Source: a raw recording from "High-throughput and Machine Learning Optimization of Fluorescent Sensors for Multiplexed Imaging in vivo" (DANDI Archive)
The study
A project that optimizes genetically encoded calcium indicators and asks how well they report neuronal activity in vivo. Neurons in the primary visual cortex of living mice express one green (eGCaMP2+ or jGCaMP7s) or red (jRGECO1a or jRCaMP1b) sensor. Several fields and depths per mouse were filmed by two-photon microscopy, with spontaneous activity for green sensors and drifting gratings for red ones.

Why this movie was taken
It is one of many recordings in the collection and was not chosen for what it shows. Mouse C01 (labelled "jRGECO1a Control", P90, sex not given), site 1, field 2, 130 µm deep; excitation 1100 nm. Neurons express jRGECO1a, which brightens as calcium rises with firing. Left: fluorescence in gray, fixed contrast. Right: same field, dF/F against each pixel's 25th percentile in this clip, from -8.7% (black) to +109.6% (white), lightly smoothed; its fine flickering grain is noise. The clip is an excerpt (raw frames 4532-6331 of 9640, 30 Hz), 12 raw frames averaged per movie frame (0.4 s), 0-59.6 s, so faster changes are blurred. Grating times and directions are not in the file. No scale recorded; no motion or bleaching correction; the view may be rotated or mirrored.

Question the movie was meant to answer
Does jRGECO1a fluorescence change in this field during the period of grating stimulation, and if so in which structures, when and by how much?

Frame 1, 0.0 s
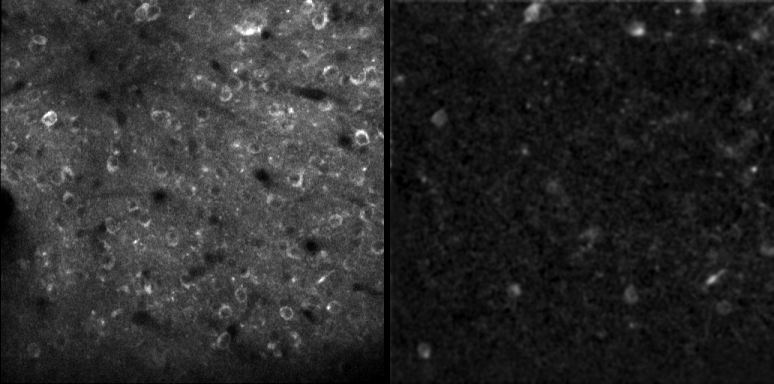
This is a sheet of upper-layer mouse visual cortex, probably layer 2/3 given the 130 µm depth. Neuronal cell bodies sit in a felt of dendrites and axons, the neuropil, crossed by blood vessels that hold no sensor and appear as dark gaps. Many somata look like rings because jRGECO1a fills the cytoplasm and is largely kept out of the nucleus. When a neuron fires, voltage-gated channels admit calcium; calmodulin in the sensor binds it and grips its partner peptide, and the red fluorophore brightens. Buffering and pumps then clear the calcium, so the signal trails the spikes. Many neurons in mouse visual cortex prefer particular grating directions, so a stimulus would be expected to recruit a subset, though grating times are unknown here.

At the start, activity is sparse. A handful of scattered somata stand moderately above their own baselines, along with a short, slender structure in the lower part of the field, probably a neurite, and a few bright puncta that could be processes cut in cross-section. Most ringed cells and the neuropil sit near baseline, including nearly all of the enlarged region. Bright resting rings are not necessarily active cells, since expression also sets brightness. One frame cannot say whether the raised signals are rising, decaying or partly movement.

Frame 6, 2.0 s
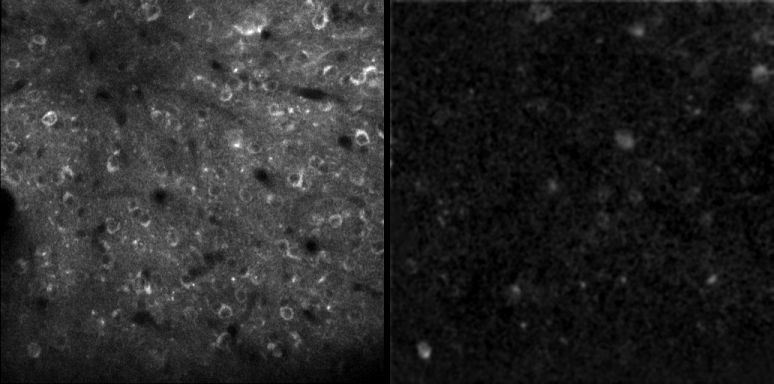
Individual neurons are firing at staggered times, each drawing in calcium and then clearing it, with no field-wide wave. In the enlarged region one soma rises above baseline by 0.8 s and another by 1.2 s, and both are still raised at 2.0 s. A third, next to the first, builds from 0.4 s to 1.2 s and then fades. Fast onset with slower decline fits spike-driven entry through voltage-gated channels followed by extrusion and sensor unbinding.

Several somata raised at the start had not finished firing. The top soma, the far-left ringed soma and one near the centre climb further at 0.4 s, the far-left one roughly doubling its rise, and only then decline to less than half of that peak by 2.0 s. One near the lower edge instead dims first, then climbs again to its strongest by 1.6 s, probably a new burst.

Around 1.2 s, fine processes brighten beside the active somata and are mostly gone 0.4 s later. Thin dendrites usually clear calcium faster because of their high surface-to-volume ratio, though brief focal shift could contribute. The lower neurite also re-brightens at 1.2 s. Most responses are a few tens of percent, though the top soma reaches about 90%; stimulus locking cannot be judged.

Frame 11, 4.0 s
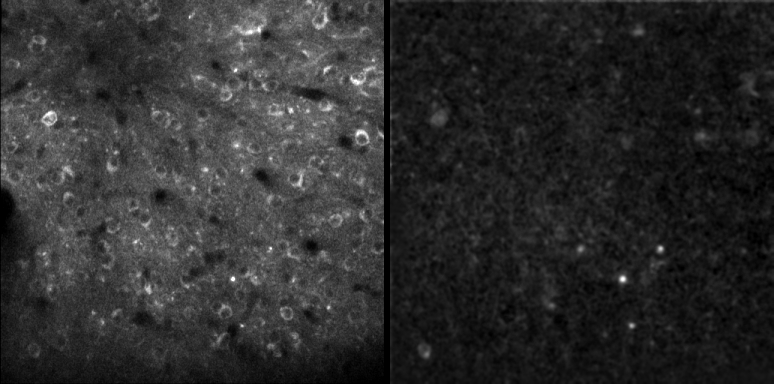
Activity is passing from one small set of neurons to another, with calcium clearing in the first group as new cells fire. The soma near the centre of the enlarged region decays steadily to near baseline by 4.0 s, about two seconds, consistent with extrusion plus slow sensor unbinding. A structure at the top of the field peaks around 2.4-2.8 s and fades, while a brightly expressing ringed soma on the far left rises by 3.6 s. The lower-edge cell dims to about 3.2 s and climbs again, suggesting repeated bursts.

Puncta now outshine the somata. One in the lower field brightens at 2.4 s, persists and is strongest at 4.0 s, when another appears nearby. They are probably boutons or dendrites cut across; their different onsets argue against a single focal shift, though local movement of bright jRGECO1a aggregates remains possible. The neuropil looks faintly raised at 4.0 s, too little yet to call a stimulus response.

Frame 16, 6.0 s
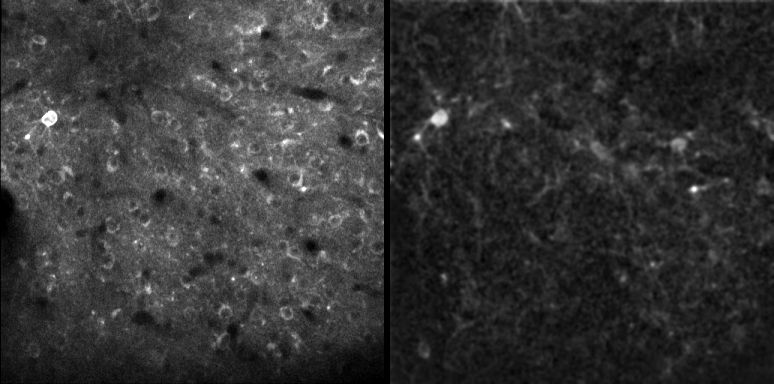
After a lull around 4.8-5.2 s, when most somatic calcium signals have cleared, several neurons and the surrounding neuropil become active almost together. At 5.6 s a dimly expressing cell near the centre of the field lights up in its soma and radiating dendrites, as does a neighbour with shorter processes. Such filling of the tree suggests a burst whose spikes back-propagate and open dendritic calcium channels. By 6.0 s most of the central cell's branches have faded while its soma stays raised.

The far-left ringed soma, which had returned to near baseline, rises again at 5.6 s and roughly doubles its fluorescence by 6.0 s, with processes and a bright spot beside it.

The neuropil joins in: averaged away from active cells, it climbs from about 1% at 5.2 s to about 8% at 6.0 s in every part of the field, strongest in the upper half, with new fine structures in it. Many axons and dendrites have therefore taken in calcium within under a second, well beyond the faint rise at 4.0 s. This fits shared drive, from a grating or a brain-state change, which one event cannot separate. Quiet ringed cells keep their sharpness, so a focal shift is an unlikely cause. The main lower punctum had been dimming since about 5 s, on its own course.

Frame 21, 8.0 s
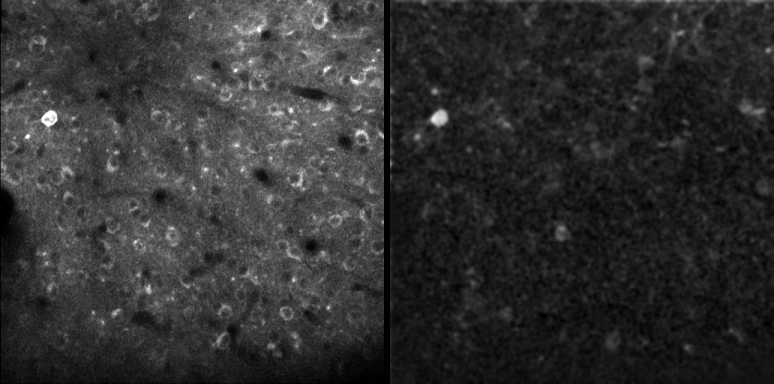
The near-synchronous episode is breaking up: most of the neurons it recruited are clearing calcium while others fire in turn. The dim central cell and its neighbour lose about half of their rise over 1.5-2 s. The bright punctum with its attached process falls to a third by 6.8 s and is nearly gone by 7.2 s; faster clearance in a thin neurite would explain that.

The far-left neuron behaves differently. Its soma dips at 6.8 s, brightens again at 7.2 s and is still high at 8.0 s, while its processes fade. Renewed spiking probably replenishes somatic calcium before extrusion finishes, so this is not one slow decay.

Below the centre, another soma lights abruptly at 6.4 s with thin processes, declines, then rises again at 7.6 s, suggesting two bursts. Two adjacent upper somata and a structure near the right edge join at 7.2 s. The neuropil is past its peak but has not returned to baseline: it falls from about 7% at 6.4 s to 5% at 8.0 s and stays higher in the upper half. The shared drive therefore outlasts the first bursts, and the staggered somatic onsets ride on a field-wide rise that is fading slowly.

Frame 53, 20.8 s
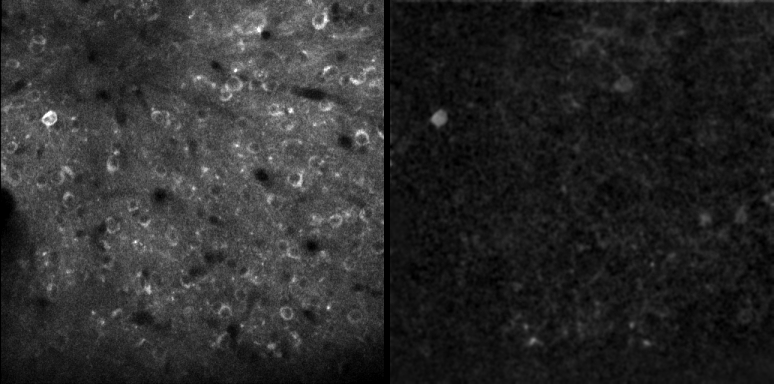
Three widely separated neurons have fired strong bursts, two of them around a second, smaller field-wide rise, and each then spent several seconds clearing the calcium. The earlier episode has died away by 10.0 s. A right-edge soma passes the +110% display limit at 11.6 s and is down to about a third of that by 13.2 s.

An upper-right neuron, quiet at 12.8 s, lights up strongly at 13.2 s along with its thick process, probably a main dendrite. At 13.6 s the far-left neuron, only moderately raised at 12.8 s, also exceeds the limit, and calcium fills a fan of dendrites. Back-propagating spikes would explain this filling, and the unchanged surrounding rings argue against focal shift as the cause. At 14.0 s the neuropil reaches about 6%, from 1% at 12.8 s, and a right-side cell lights up with radiating processes. This comes eight seconds after the rise at 6.0 s; shared drive is likely, but two events do not make a rhythm.

The far-left dendrites clear by 14.8 s, but its soma takes until about 18.8 s; the upper-right soma stays bright longer, perhaps through continued spiking. Two left-edge somata peak in turn, at 14.8 and 16.0 s, and a punctum with a faint oblique process, raised from 14.4 s, is brightest from 15.6 to 17.6 s, probably a neurite.

By 18.8 s the field is nearly quiet and the neuropil back at baseline. The far-left soma is active again at 20.0 s, more weakly and without visible dendritic filling, and is decaying at 20.8 s.

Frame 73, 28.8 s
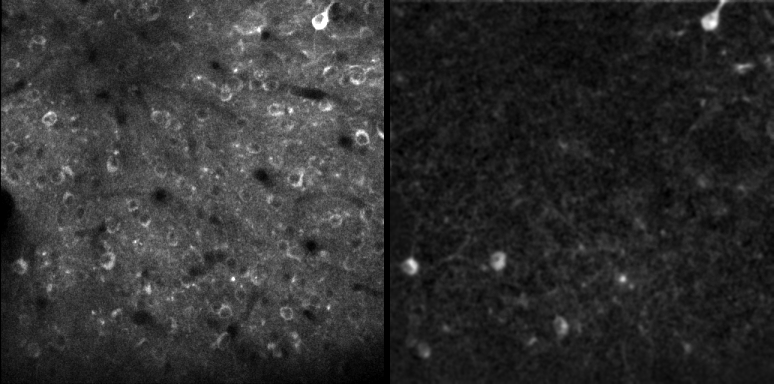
Activity passes from a co-active group in the right half of the field to neurons on the lower left and at the upper right. An upper cell bursts alone at 21.2 s. At 22.0-22.4 s the neuropil then rises to about 7%, and to about 11% at the upper right, with a mesh of fine processes. A top soma, silent at 21.6 s, is already up by about half at 22.0 s and roughly doubles by 24.0 s; a ringed soma near the right edge and a top-edge cell rise with it. The group stays raised for about 3-4 s and clears from 25.6 s, while the far-left neuron has let its calcium go.

This is the third broad rise, after those at 6.0 and 14.0 s, each eight seconds apart. Gratings probably drive it: published jRGECO1a recordings in this cortex alternated a 4 s blank with a 4 s grating [PMC4846379]. A different subset fires each time, which would fit changing grating direction.

Other firing does not follow that timing. A lower-left neuron is moderately raised at 24.8 s, nearly clear at 26.0 s, then passes the display limit at 27.6 s with a short process filled, probably a stronger burst. By 28.8 s that process has faded but the soma remains bright, again suggesting faster dendritic clearance. At 28.4 s the upper-right neuron that burst at 13.2 s saturates again with its thick process, and by 28.8 s a left-edge soma lights up. These look spontaneous, or stimulus-offset responses.

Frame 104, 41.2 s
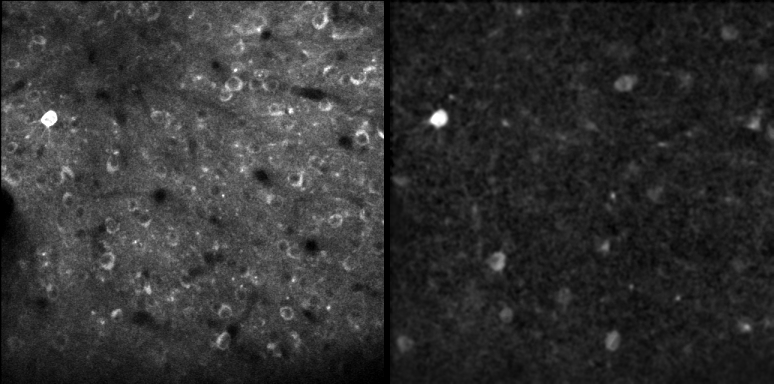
The network has passed through two field-wide episodes, the second its strongest so far. At 30.0 s the neuropil rises to about 10% everywhere, with the lower-left neuron and, by 30.4 s, a right-edge neuron past the display limit, and fades over about three seconds. At 38.0 s it jumps again, from 6% to 14%, reaching 15% at 38.4 s with a mesh of fine processes and several somata; it halves by about 40.0 s and is still some 6% up at 41.2 s. Rises at 6, 14, 22, 30 and 38 s now make a regular eight-second rhythm. A repeating grating is the likely drive, since an arousal change would not be expected to keep such time. Quiet rings stay sharp through both, so focus is not the cause.

Between them, at 35.6-36.4 s, a cluster of lower-right neurons fires with a neuropil rise mainly in the lower field, so local bursts also occur off that timing. A second right-edge soma passes the limit by 34.4 s and stays bright through 39.2 s, with branching dendrites visible at 36.0 and 37.2 s, then clears by 41.2 s. Repeated spiking probably outpaced extrusion.

The lower-left neuron peaks at both shared episodes and also near 32.0, 34.4 and 36.0 s, suggesting separate bursts. The far-left neuron starts to rise with the neuropil at 38.0 s, but saturates only from 40.4 s with dendrites filled, so its main burst comes late. The upper-right neuron's burst had cleared by about 32 s.

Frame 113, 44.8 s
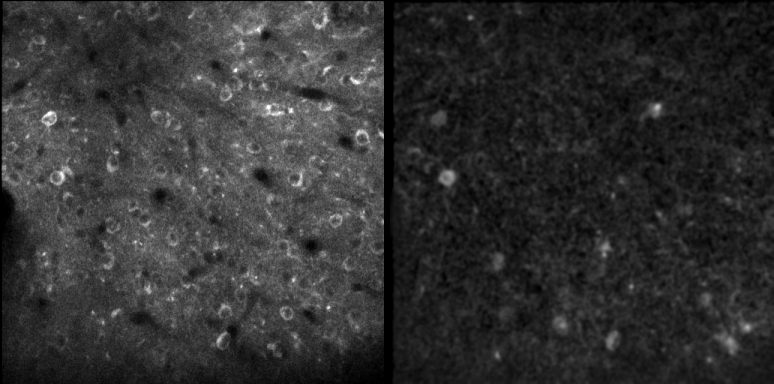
Calcium is clearing from the far-left neuron while a small group lower in the field fires almost together. The far-left soma is still near the display limit at 42.0 s, falls by about half over the next 0.8 s and is down to roughly 25% by 44.0 s, so its burst has ended and extrusion and sensor unbinding dominate.

At 43.6 s a lower-left neuron, already moderately raised, brightens again and calcium fills a long, thin process, probably a dendrite reached by back-propagating spikes. The process is dark again by 44.0 s while the soma fades more slowly, again consistent with faster clearance in thin neurites. A lower-edge soma, a small central cell and a lower-right punctum rise alongside it. The neuropil reaches only about 5%, mainly in the lower field, far below the episode at 38.4 s. This group fires between the eight-second rises, so it probably reflects local or spontaneous drive to a subset.

By 44.8 s a dim left-side cell has lit up as a ring, with an upper-right soma and a lower-right cluster. The grainier neuropil at 42.4 s comes with a small sideways displacement and loss of sharpness, so it is movement, and small neuropil changes up to about 44.4 s are uncertain.

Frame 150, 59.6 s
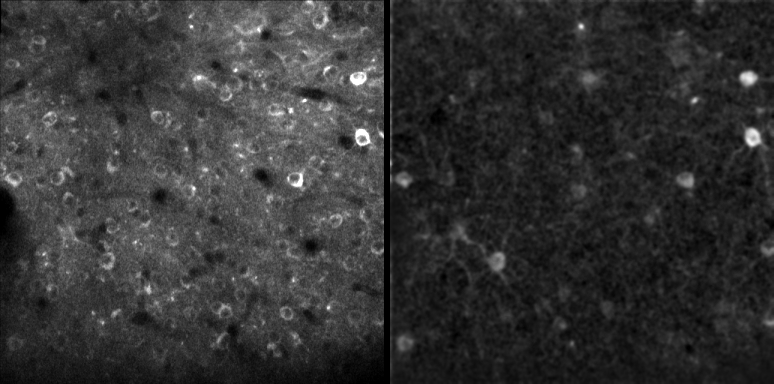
The cortex goes through the largest shared response of the clip, a deep lull, and then two smaller returns of firing. The far-left neuron restarts at 45.2 s. At 46.0 s the neuropil jumps from 5% to 14% across the whole field, reaches about 15% and stays high to 47.2 s, while more neurons are active together than at any other time. The lower-left neuron saturates at 46.8-47.2 s, a left-edge and a right-side soma fire with it, and at 47.6 s a lower-right neuron passes the display limit with its dendrites filled. Somata thus lag the neuropil, as expected if incoming axons and dendrites carry the shared input. By 49.2 s the neuropil is at baseline, and from 51.6 to 53.6 s nearly every soma is quiet.

At 54.0 s the neuropil rises again, to about 11%, but for under a second. By 54.4 s a right-edge soma exceeds the display limit with a bright process, while two lower-left somata, a top cell and a lower-right cluster are raised. The rises at 46.0 and 54.0 s keep the eight-second spacing, so a repeating grating is probably driving them.

The neurons then diverge. A ringed soma near the right edge peaks around 55.6 s, dims to 58.4 s, then bursts again by 59.6 s, refilling its dendrites. A cell to its left stays raised from 55.6 to 59.6 s, probably because continued spiking balances extrusion. By 59.6 s an upper-right soma nearly saturates, and a lower-left soma active at 54.4 s brightens amid branching dendrites. The neuropil rise at 59.2-59.6 s, about 7%, falls off the rhythm and may be spontaneous.

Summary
Layer 2/3-like visual cortical neurons take in calcium when they fire, jRGECO1a binds it and brightens, and extrusion plus sensor unbinding return the signal to baseline. Two kinds of activity overlap here. First, the neuropil brightens across much of the field at 6, 14, 22, 30, 38, 46 and 54 s, every eight seconds, with a different set of somata each time. It reaches about 6-8% above baseline in the first three rises, 15% at 38.4 and 46.4 s and 11% at 54.0 s, peaks within about a second and mostly fades before the next. Second, individual neurons burst between these rises. At 13.2-13.6 s the upper-right and far-left neurons burst strongly, and the far-left dendrites cleared before the soma did. The lower-left neuron shows little before about 22 s, then bursts strongly and repeatedly from 27.6 to about 39 s, more weakly near 41-44 s, strongly near 47 s, and again near 54 and 59.6 s. The far-left neuron began to rise with the neuropil at 38.0 s but saturated only from 40.4 s. The field was nearly quiet at 18.8 s and at 51.6-53.6 s.

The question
Yes, fluorescence changes, and part of the change is very probably grating-driven although the file gives no grating times. The eight-second rhythm matches the published protocol for this sensor, a 4 s blank then a 4 s grating, eight directions shown five times [PMC4846379]; forty such trials also fit the 321 s length of the recording. A similar rhythm, at nearly the same phase from the start of recording, appears in another field of this mouse and in three fields of another mouse with jRCaMP1b, which spontaneous activity would not produce. The neuropil follows the rhythm most faithfully, at about 6-15%; in mouse V1 neuropil responses to gratings are known to be more reliable than those of neighbouring somata [PMC5519560]. Somata respond sparsely and variably: many rise by a few tens of percent, while the strongest exceed the 110% display limit, so their true peaks are unknown. Onsets cluster in the two seconds after each rise begins, but many bursts fall outside, as at 28.4, 36.0, 43.6 and 59.6 s. Direction tuning cannot be judged, since eight directions take 64 s and this clip holds about seven trials. Movement is clear only around 42.4-44.4 s.

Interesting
First, the lower-left neuron switches from near silence to irregular bursts, often 1-3 s apart. It ignores the rises at 6 and 14 s, responds weakly at 22 s, then fires at all four later ones as well as between them. A change in arousal or excitability could add to a stimulus response. The switch is clear; its cause is not. Aligning the full recording to grating, running and pupil records would test it.

Second, dendritic filling varies between bursts. The far-left neuron's dendrites fill at 13.6 s but not visibly during its weaker 20.0 s event. Stronger bursts may back-propagate further or recruit dendritic calcium channels. I am moderately confident in the difference, less in the mechanism, since weak dendritic signals may be lost in noise. Faster imaging of soma and dendrites with electrical recording would help.

Third, the bright lower punctum of 2.4-5.2 s is gone by 7 s, then lights up repeatedly at the same spot between about 28 and 37 s. jRGECO1a does accumulate in lysosomes [PMC4846379], but a moving aggregate would hardly return to exactly one place, so a bouton or a dendrite cut across is likelier. Volumetric imaging with a calcium-insensitive marker, then lysosomal staining, could settle it.

